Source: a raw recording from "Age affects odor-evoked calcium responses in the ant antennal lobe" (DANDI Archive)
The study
The authors image odour-evoked calcium signals throughout the antennal lobe of living clonal raider ants (Ooceraea biroi) and ask whether odour coding differs between workers about two weeks old (nurse-like) and two months old (forager-like). Ants receive one of five general odorants, two alarm pheromones or paraffin oil solvent.

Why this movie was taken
It is one recording of many, not chosen for what it shows; the same ant has at least one other 3-hexanone recording. This is an 18-day-old line B worker (ie1-DsRed, ObirOrco-QF2, 15xQUAS-GCaMP6s), right antennal lobe; up is lateral, right anterior. GCaMP6s reports calcium in Orco-positive olfactory sensory axons in the glomeruli. 48% 3-hexanone was triggered from 2.4 to 7.4 s. Two-photon, 40 volumes 1.21 s apart, 0 to 47.18 s; 0.385 µm pixels. Top: mean of 4 planes, 25-70 µm deep; bottom: 85-130 µm. Left: fluorescence, contrast set per row; right: dF/F against the first 3 volumes (dark grey none, brighter a rise, black a fall). Only 8 of 33 planes are used, so some glomeruli are missed. Planes are aligned in x and y only; depth shifts can cause flicker or lobe-wide bright and dark mottling, and bleaching can cause slow dimming.

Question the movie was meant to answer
Does calcium in the sensory axons change around 3-hexanone delivery in this young ant, and if so where, when and for how long?

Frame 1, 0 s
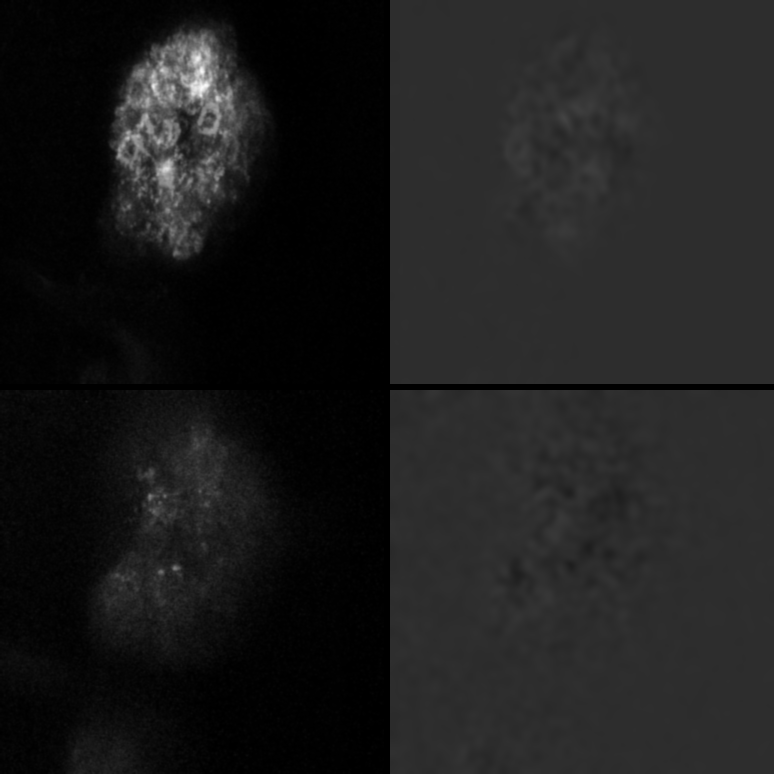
The system is the right antennal lobe, the first olfactory relay in the ant brain. Antennal sensory neurons carry odorant receptors paired with Orco. When an odorant opens these channels, the neurons fire, and spikes reaching their axon terminals admit calcium, which drives transmitter release onto projection neurons and local interneurons. In insects generally, neurons sharing a receptor converge on the same glomerulus, so an odour is represented by which glomeruli are active. Clonal raider ants have roughly 500 glomeruli. The experiment asks which terminals 3-hexanone, a ketone used here as a general odorant, recruits in a young worker.

Before delivery, the lobe is at rest. Resting GCaMP6s outlines the Orco axons: in the shallower planes, several glomeruli appear as rings around dimmer cores, consistent with sensory terminals concentrated at the rim, where projection and local neurites probably occupy the centre. The deeper lobe is fainter with scattered bright spots, probably because light scatters at depth; dimness there does not mean low calcium. No glomerulus stands out in dF/F, only faint fine mottling. Since this volume belongs to the baseline, that flatness is partly built in and shows no large imbalance among these first volumes, rather than silent axons.

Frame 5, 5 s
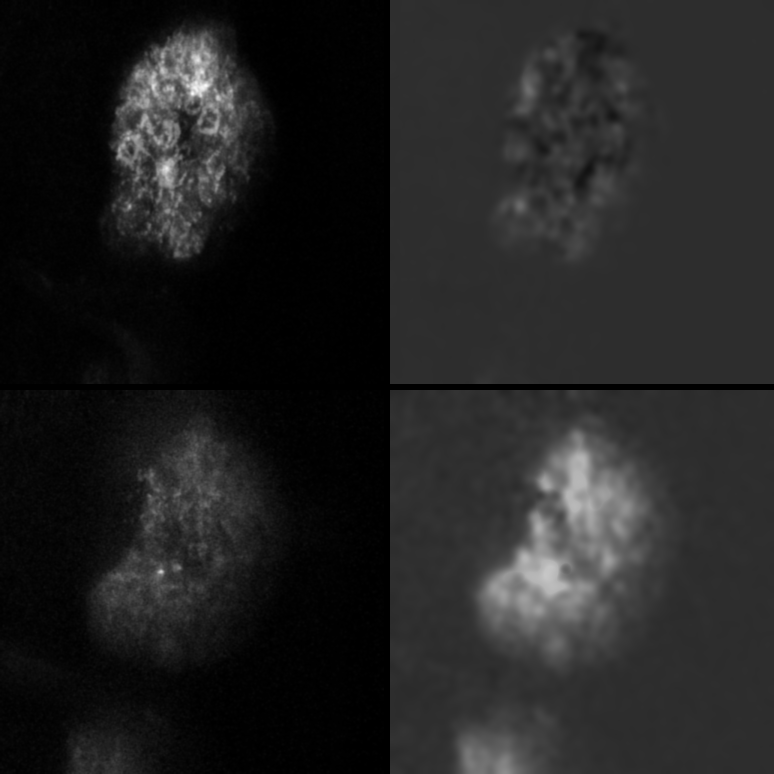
Sensory axons in the deeper lobe have very probably begun responding to 3-hexanone: between 3.6 and 4.8 s, within about 2.4 s of the trigger, GCaMP6s rises by roughly 60% across these planes, somewhat more (about 75%) in a posteromedial patch. Odour-opened Orco channels would drive spikes that let calcium into many terminals at once, either because a high dose recruits many receptor types or because scatter at depth blurs fewer glomeruli together.

The shallower axons respond little, about 4% on average. Their rings hold their pattern, with rises of 15 to 25% in the posterior groups among small scattered falls, so this is not a uniform lobe-wide gain.

Movement is a weaker rival than it looks in the mottled panels: the shallow rings match the previous volume at least as well as the baseline volumes match each other, and the two deep bright spots persist. A separate patch of tissue medial to the lobe rises too, by about 75%, as a second odour-responsive region could do. At 3.6 s the deep mean is only about 6% up and patchy, too little to call an onset.

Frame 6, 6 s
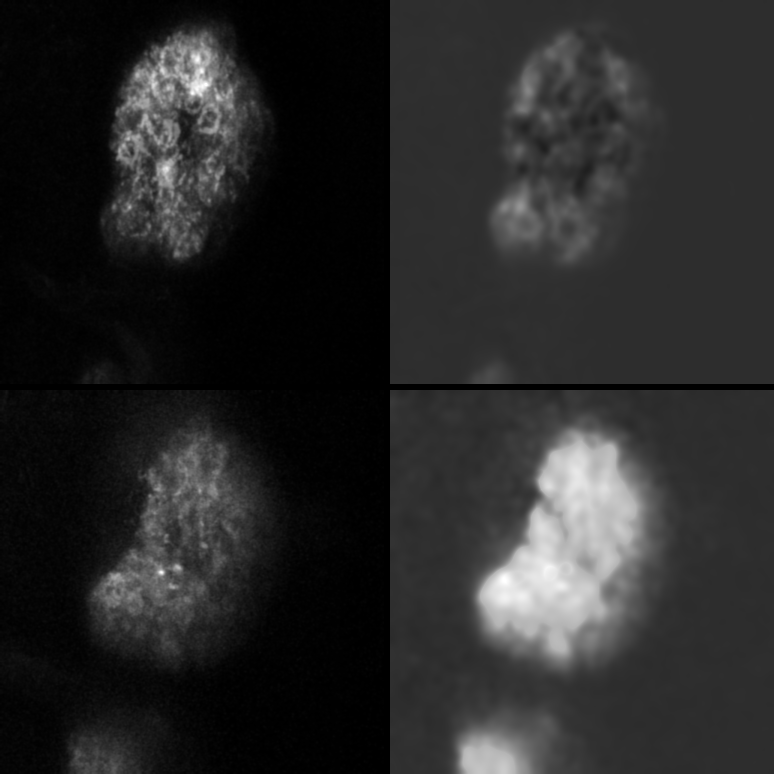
Calcium is now building strongly in the Orco axons while 3-hexanone is still on. Between about 4.8 and 6.1 s, GCaMP6s in the deeper lobe goes from roughly 60% to 150% above rest. The patchy early rise fills in, strongest posteromedially at about 225%, while the anteromedial margin lags. Continued odour-driven spiking, with calcium entering faster than terminals clear it, would produce this climb, and the indicator's own rise adds some delay.

The shallower axons now join in locally. Posteromedial glomeruli brighten by about 75% as rings around dimmer cores, as expected if calcium rises in rim terminals, while the central and lateral lobe gains only about 5 to 15%. Those terminals are weakly driven rather than suppressed, since almost none now lies clearly below baseline.

This weakens the movement explanation: the shallow rings keep their places, two deep bright spots persist, and the deep rise has grown. A depth shift may still contribute. The patch medial to the lobe rises in step; it is possibly the left antennal lobe, responding through the other antenna.

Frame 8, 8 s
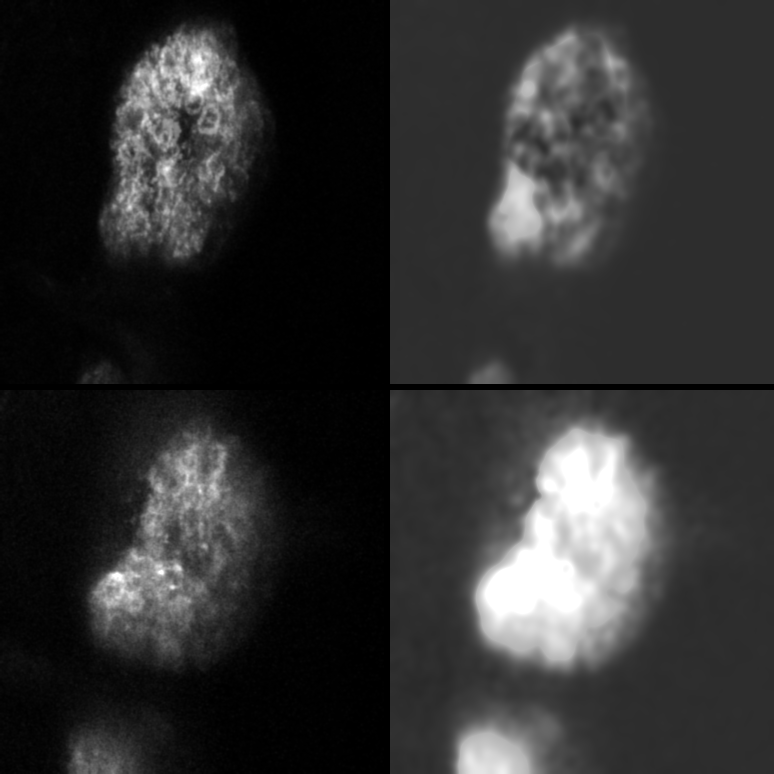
Calcium in the Orco axons keeps climbing past the end of the 3-hexanone trigger: the deeper lobe averages about 230% above rest at 7.3 s and 290% at 8.5 s, a second after the valve command ended. Odour lingering in the airstream or at the receptors could keep the neurons firing, and slow GCaMP6s kinetics could add lag, so this does not yet show activity outlasting the odour.

The deep response now has two strong territories, posteromedial and lateral, separated by weaker tissue, while the lagging anterior and anteromedial margins fill in. dF/F reaches the display ceiling in both, but the fluorescence itself shows the posteromedial terminals well ahead, at about 500% against 300% laterally.

In the shallower planes, the posteromedial cluster fills in strongly, to about 260%, and raw GCaMP6s brightens there. Terminals just lateral to it gain only about 20%, so the response is regional in strength, with no fall that would suggest inhibition. A posterior ring loses definition and the deep spots change, so a small depth shift probably contributes, especially to the mottling.

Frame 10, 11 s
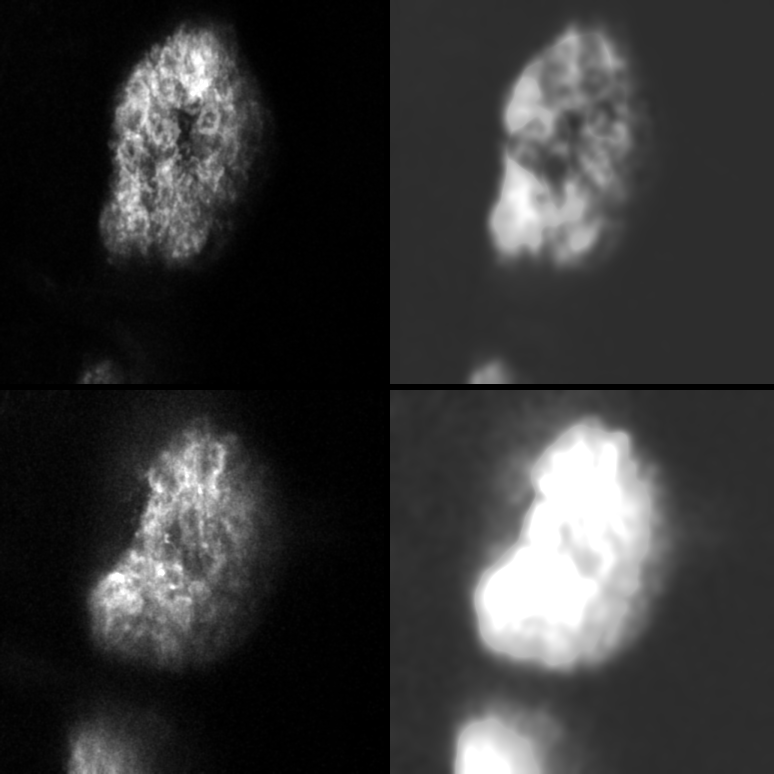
Orco axon calcium is still rising at about 10.9 s, some 3.5 s after the valve command ended. Slow GCaMP6s decay could prolong a signal but would not readily raise it this late, so calcium is probably still entering terminals. Odour lingering in the airstream or antennal cuticle, or receptor neurons firing beyond the odour, could each sustain it.

In the deeper lobe, which now averages about 400% above rest, the posteromedial and lateral territories join along the posterior side, leaving weaker terminals in the centre and toward the anterior margin. In the shallower planes, a second, posterolateral cluster climbs steadily, from about 60% at 8.5 s to 90% and then about 120%, while the posteromedial cluster passes 400% and medial glomeruli fill in. Terminals between the two clusters gain only about 40%, so recruitment is still regional in strength.

Some of the change is suspect: shallow rings and deep spots alter in texture, and posterior rings that were crisp at rest are fading from view, suggesting a depth shift or tilt. The patch medial to the lobe still rises in step.

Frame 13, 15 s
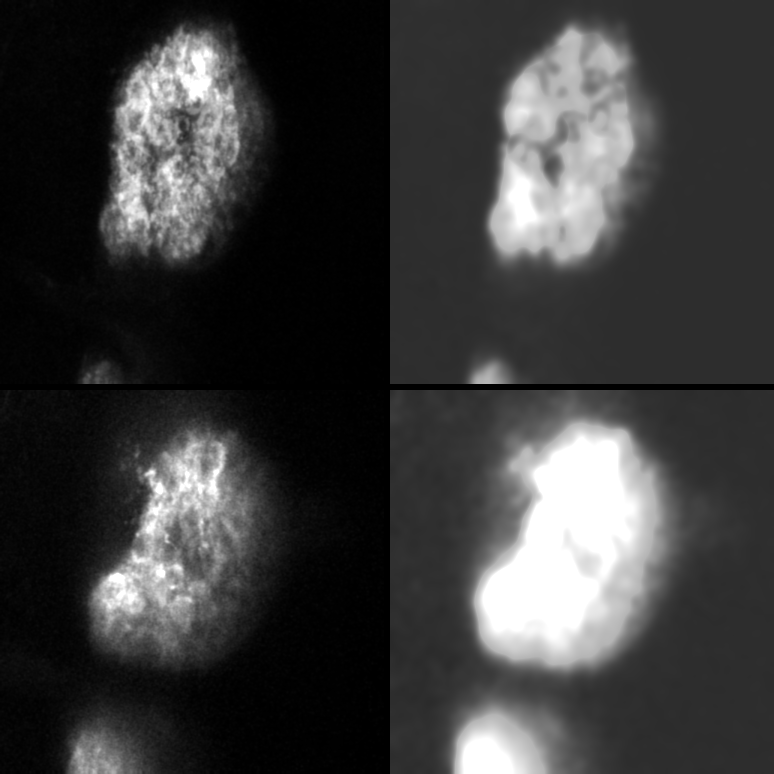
Calcium in the deeper Orco axons has reached its peak, about 6 s after the valve command ended: GCaMP6s averages some 490% above rest at 13.3 s and is level or very slightly lower at 14.5 s. The posteromedial terminals reach about 750%. Entry and clearance are therefore close to balanced, even though the dF/F panel, held at its ceiling, cannot show it.

In the shallower lobe, elevation now extends across most glomeruli. It spreads anteriorly and medially, mostly by 13.3 s and more slowly to 14.5 s, and the medial and central-anterior groups are still climbing. The posteromedial cluster, which led, stays strongest and gains little after 12 s, while terminals between the two posterior clusters stay lowest, at about 65%. Lingering odour could be recruiting less sensitive receptor neurons, or firing could simply be continuing.

A depth shift accompanies this spread and explains part of it. Posterior rings have disappeared, a small ring appears inside the central gap where none was seen, and bright points emerge at the deep posterolateral margin, probably axons or other labelled tissue entering these planes. The medial patch has peaked in step with the lobe.

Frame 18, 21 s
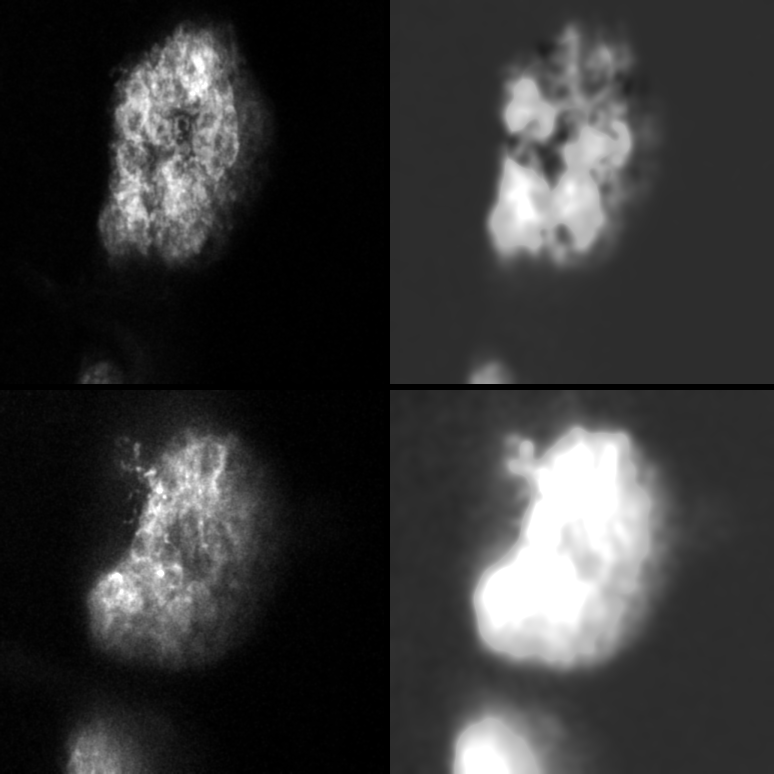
Calcium is now leaving Orco terminals at both depths, about 13 s after the valve command ended. In the deeper lobe GCaMP6s falls steadily, from about 480% above rest at 14.5 s to 390%. The strongest territories fall with the rest, although they remain at the display ceiling, and the medial patch declines in parallel. Firing is probably waning as odour clears, so pumps and exchangers remove calcium faster than it enters; the gradual fall means that some drive continues.

In the shallower axons the response becomes regional again. The lateral lobe falls by more than half, from about 65% to 30%, and the anterior part by about 40%, though almost none of it is yet below baseline. The posteromedial cluster stays strongest and loses little, while the medial and central-anterior groups peaked only at about 16 s and still hold nearly all their rise. Such glomeruli may have more sensitive receptors or longer afterdischarge.

The displacement has not reversed. The branching points at the deep posterolateral margin sharpen and brighten while the lobe dims, the small ring in the central gap stays, and the shallow pattern does not return toward its resting layout, so part of this regional contrast may come from tissue that has changed plane.

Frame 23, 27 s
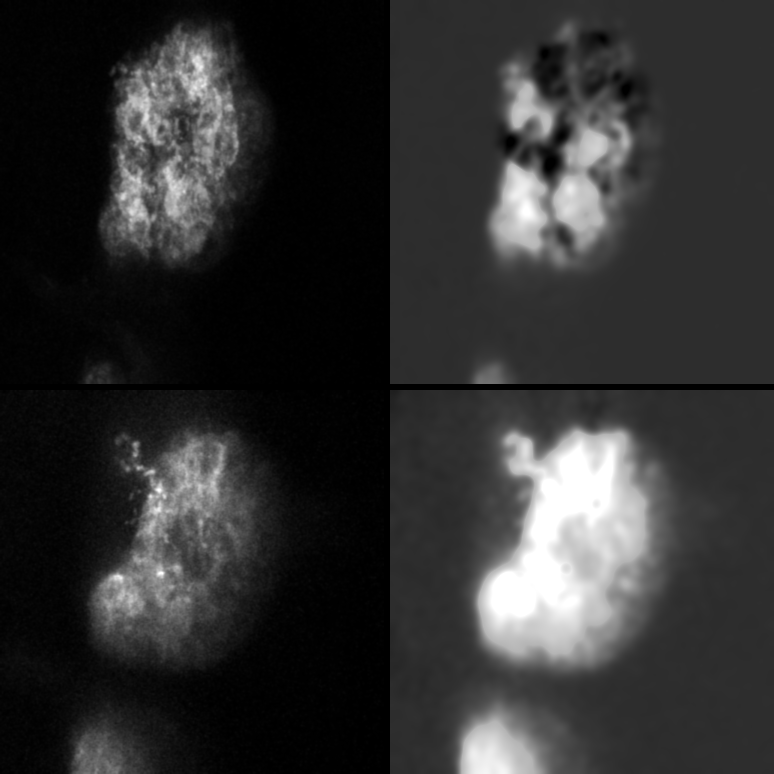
Calcium continues to clear from the Orco axons about 19 s after the valve command ended. In the deeper lobe GCaMP6s drops from about 390% to 280% above rest, and much of the medial and central territory falls below the display ceiling, while a rounded posteromedial core and the lateral band stay at or near it. Posteromedial, lateral and central terminals have all lost about 40 to 50% of their peak, so the surviving cores mainly reflect a higher start, not clearly slower clearance. Firing is probably waning as odour clears, so calcium removal outpaces entry.

The decline is not entirely smooth: between 24.2 and 25.4 s the deeper lobe loses about 14% of its brightness and the shallower lobe about 7%, unevenly, while the deep posterolateral points brighten and then hold. A small further depth slip probably adds to the calcium fall there.

In the shallower lobe all four responding groups dim by a similar modest amount, the central-anterior least. Lateral terminals and those between the posterior clusters return to their resting level, and patches of them drop below it from about 25 s. Residual tilt, bleaching or reduced resting activity could explain this; inhibition is unproven.

The patch medial to the lobe fades too, favouring a second odour-responsive region.

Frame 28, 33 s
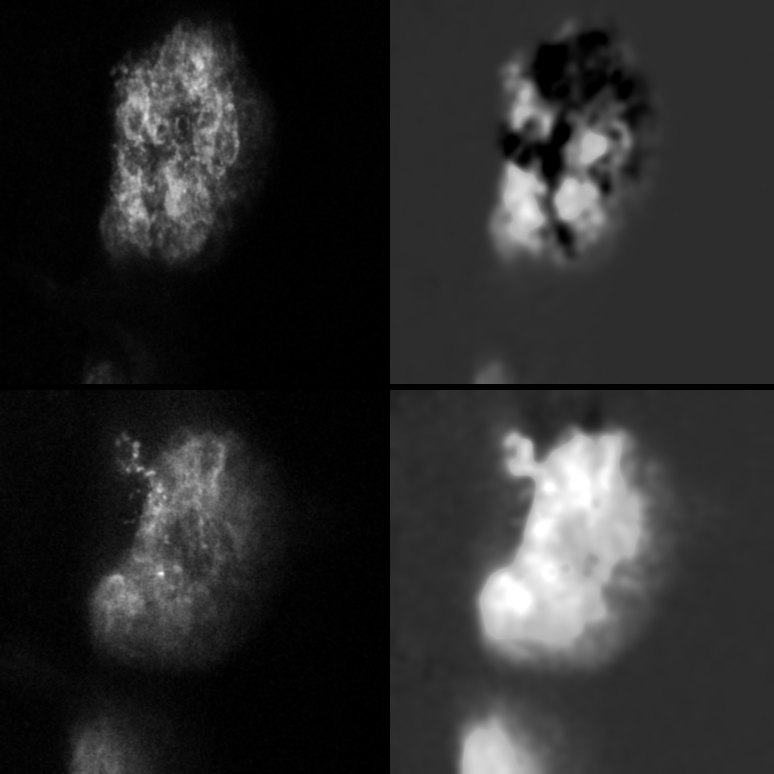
Calcium removal continues to outpace entry, so the response is shrinking to cores without having ended about 25 s after the valve command closed. In the deeper lobe, GCaMP6s falls smoothly and most territory leaves the display ceiling, the lateral band included; mainly the rounded posteromedial core stays near it. Such slow, graded clearance fits waning receptor-neuron firing better than an abrupt stop blurred by GCaMP6s decay, although bleaching may add to the decline.

In the shallower axons, all the responding groups dim, the posterolateral one most, while the posteromedial cluster remains strongest. Terminals around them sink further below baseline, and a low strip now separates the posteromedial and medial clusters more completely. Rings hold their places, so new movement is unlikely to drive this; bleaching, an uncorrected earlier tilt or reduced resting activity remain possible.

The patch medial to the lobe fades in parallel. The deep posterolateral points change much less, still suggesting displacement.

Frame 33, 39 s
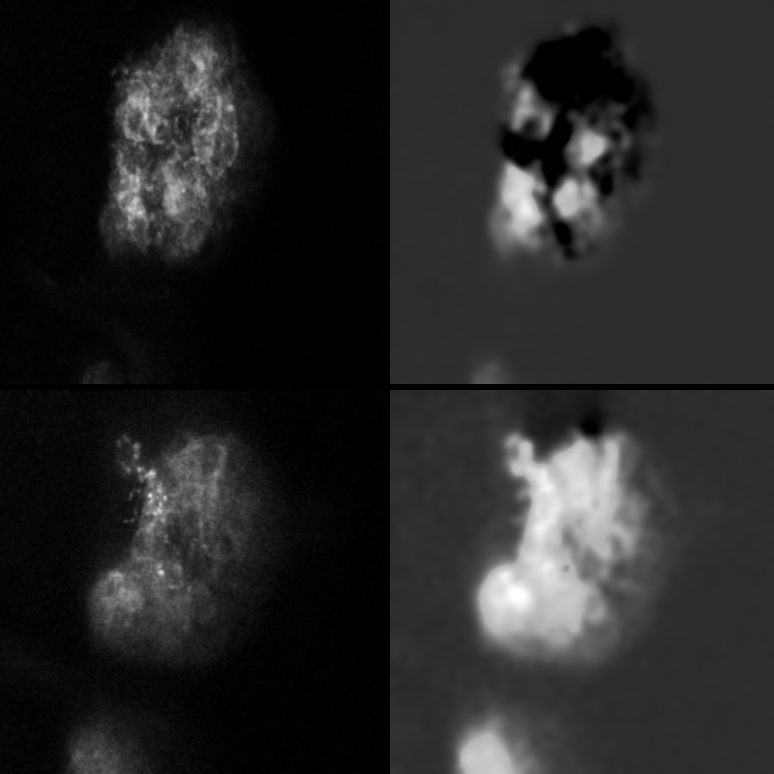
Calcium keeps draining from the Orco axons about 31 s after the valve command ended. In the deeper lobe GCaMP6s falls smoothly to about 140% above rest: central and anteromedial terminals that were weak at the peak approach baseline first, opening gaps, while the bright posteromedial core contracts but stays near 250%. The patch medial to the lobe fades too. This fits waning firing, with the most strongly driven terminals the last to clear.

In the shallower lobe, the posteromedial cluster is still strongest and hardly changes, while the posterolateral, medial and central-anterior groups shrink slowly. Lateral terminals sink to about 40% below baseline as one nearly continuous area.

Slow drift or tilt probably contributes. Deep texture changes more over this interval than over the one before, and a spot at the deep lateral edge turns from slightly raised to clearly below baseline. Bleaching alone is unlikely to explain the lateral loss, since the same region lost only about 8% by this time when this ant received propionic acid. Displacement plus bleaching could account for it without inhibition, and some residual elevation beside the deep posterolateral points may not be calcium.

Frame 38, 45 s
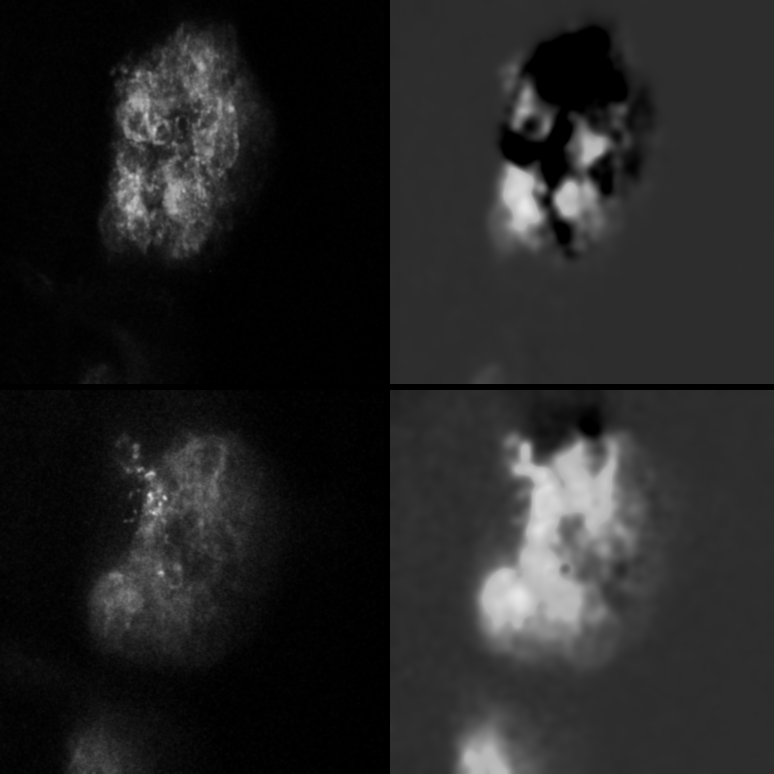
Orco axon calcium is still clearing about 37 s after the valve command ended, and recovery remains incomplete. In the deeper lobe, GCaMP6s falls gradually: even the posteromedial core drops from the display ceiling, the medial margin fades, and gaps widen through the centre, leaving the posterior strip and lateral band separated from the weak anteromedial terminals. The absence of any abrupt step favours slowly waning input, probably residual odour or receptor-neuron afterdischarge, with bleaching adding to the decline. The patch medial to the lobe shrinks in parallel.

In the shallower axons the pattern barely changes. The posteromedial cluster stays strongest, the medial and central-anterior groups dim slightly, and the posterolateral group narrows around a low core. Lateral terminals remain below baseline.

Rings hold their places, so fresh movement is minor, but the earlier displacement persists: posterolateral points only thin slightly. Some residual elevation there may never resolve. Without a solvent trial here, the timing supports an odour-evoked response but does not prove 3-hexanone specificity.

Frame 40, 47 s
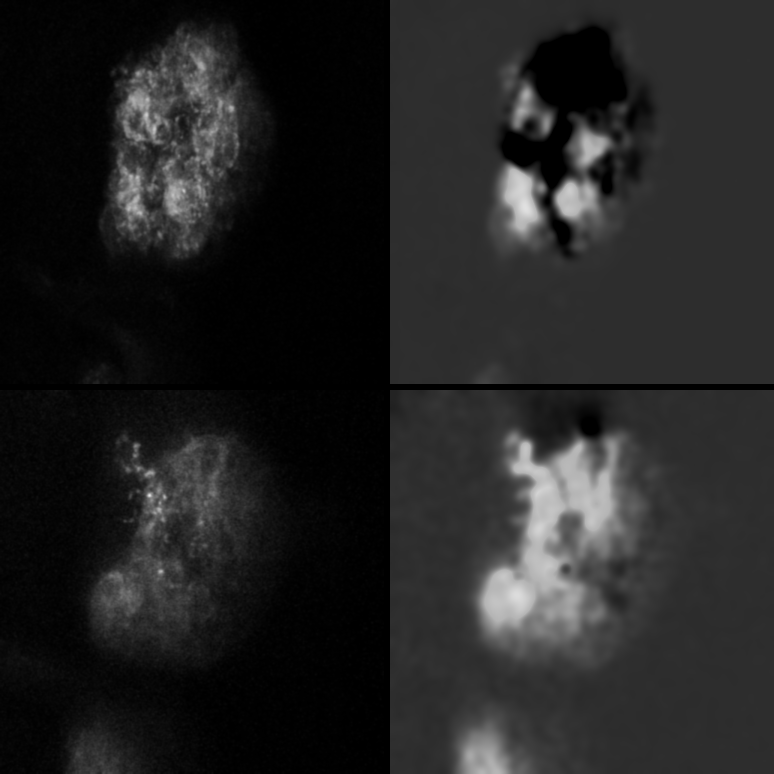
Calcium is still draining from the deeper Orco axons as the recording ends, about 40 s after the valve command closed. Over these last volumes, GCaMP6s falls most in the medial terminals just anterior to the posteromedial core, where a continuous elevation breaks into weak patches. The rounded core fades less and now stands apart, at about 150% above rest, so it probably holds one or a few strongly driven glomeruli. The patch medial to the lobe dims slightly, while the shallower pattern barely changes.

The posterior strip and lateral band keep sharp, branched edges that partly follow the labelled points, so displacement may sustain some of their signal; the posteromedial core is better evidence of lasting calcium.

Overall, calcium rose within about 2.4 s of the trigger, was strongest posteromedially, peaked in the deeper lobe at about 13 s, 6 s after the command ended, and took some 16 s more to fall by half, ending still about 80% above rest. Lingering odour or receptor afterdischarge could explain this; one trial cannot separate them, or establish an age effect.

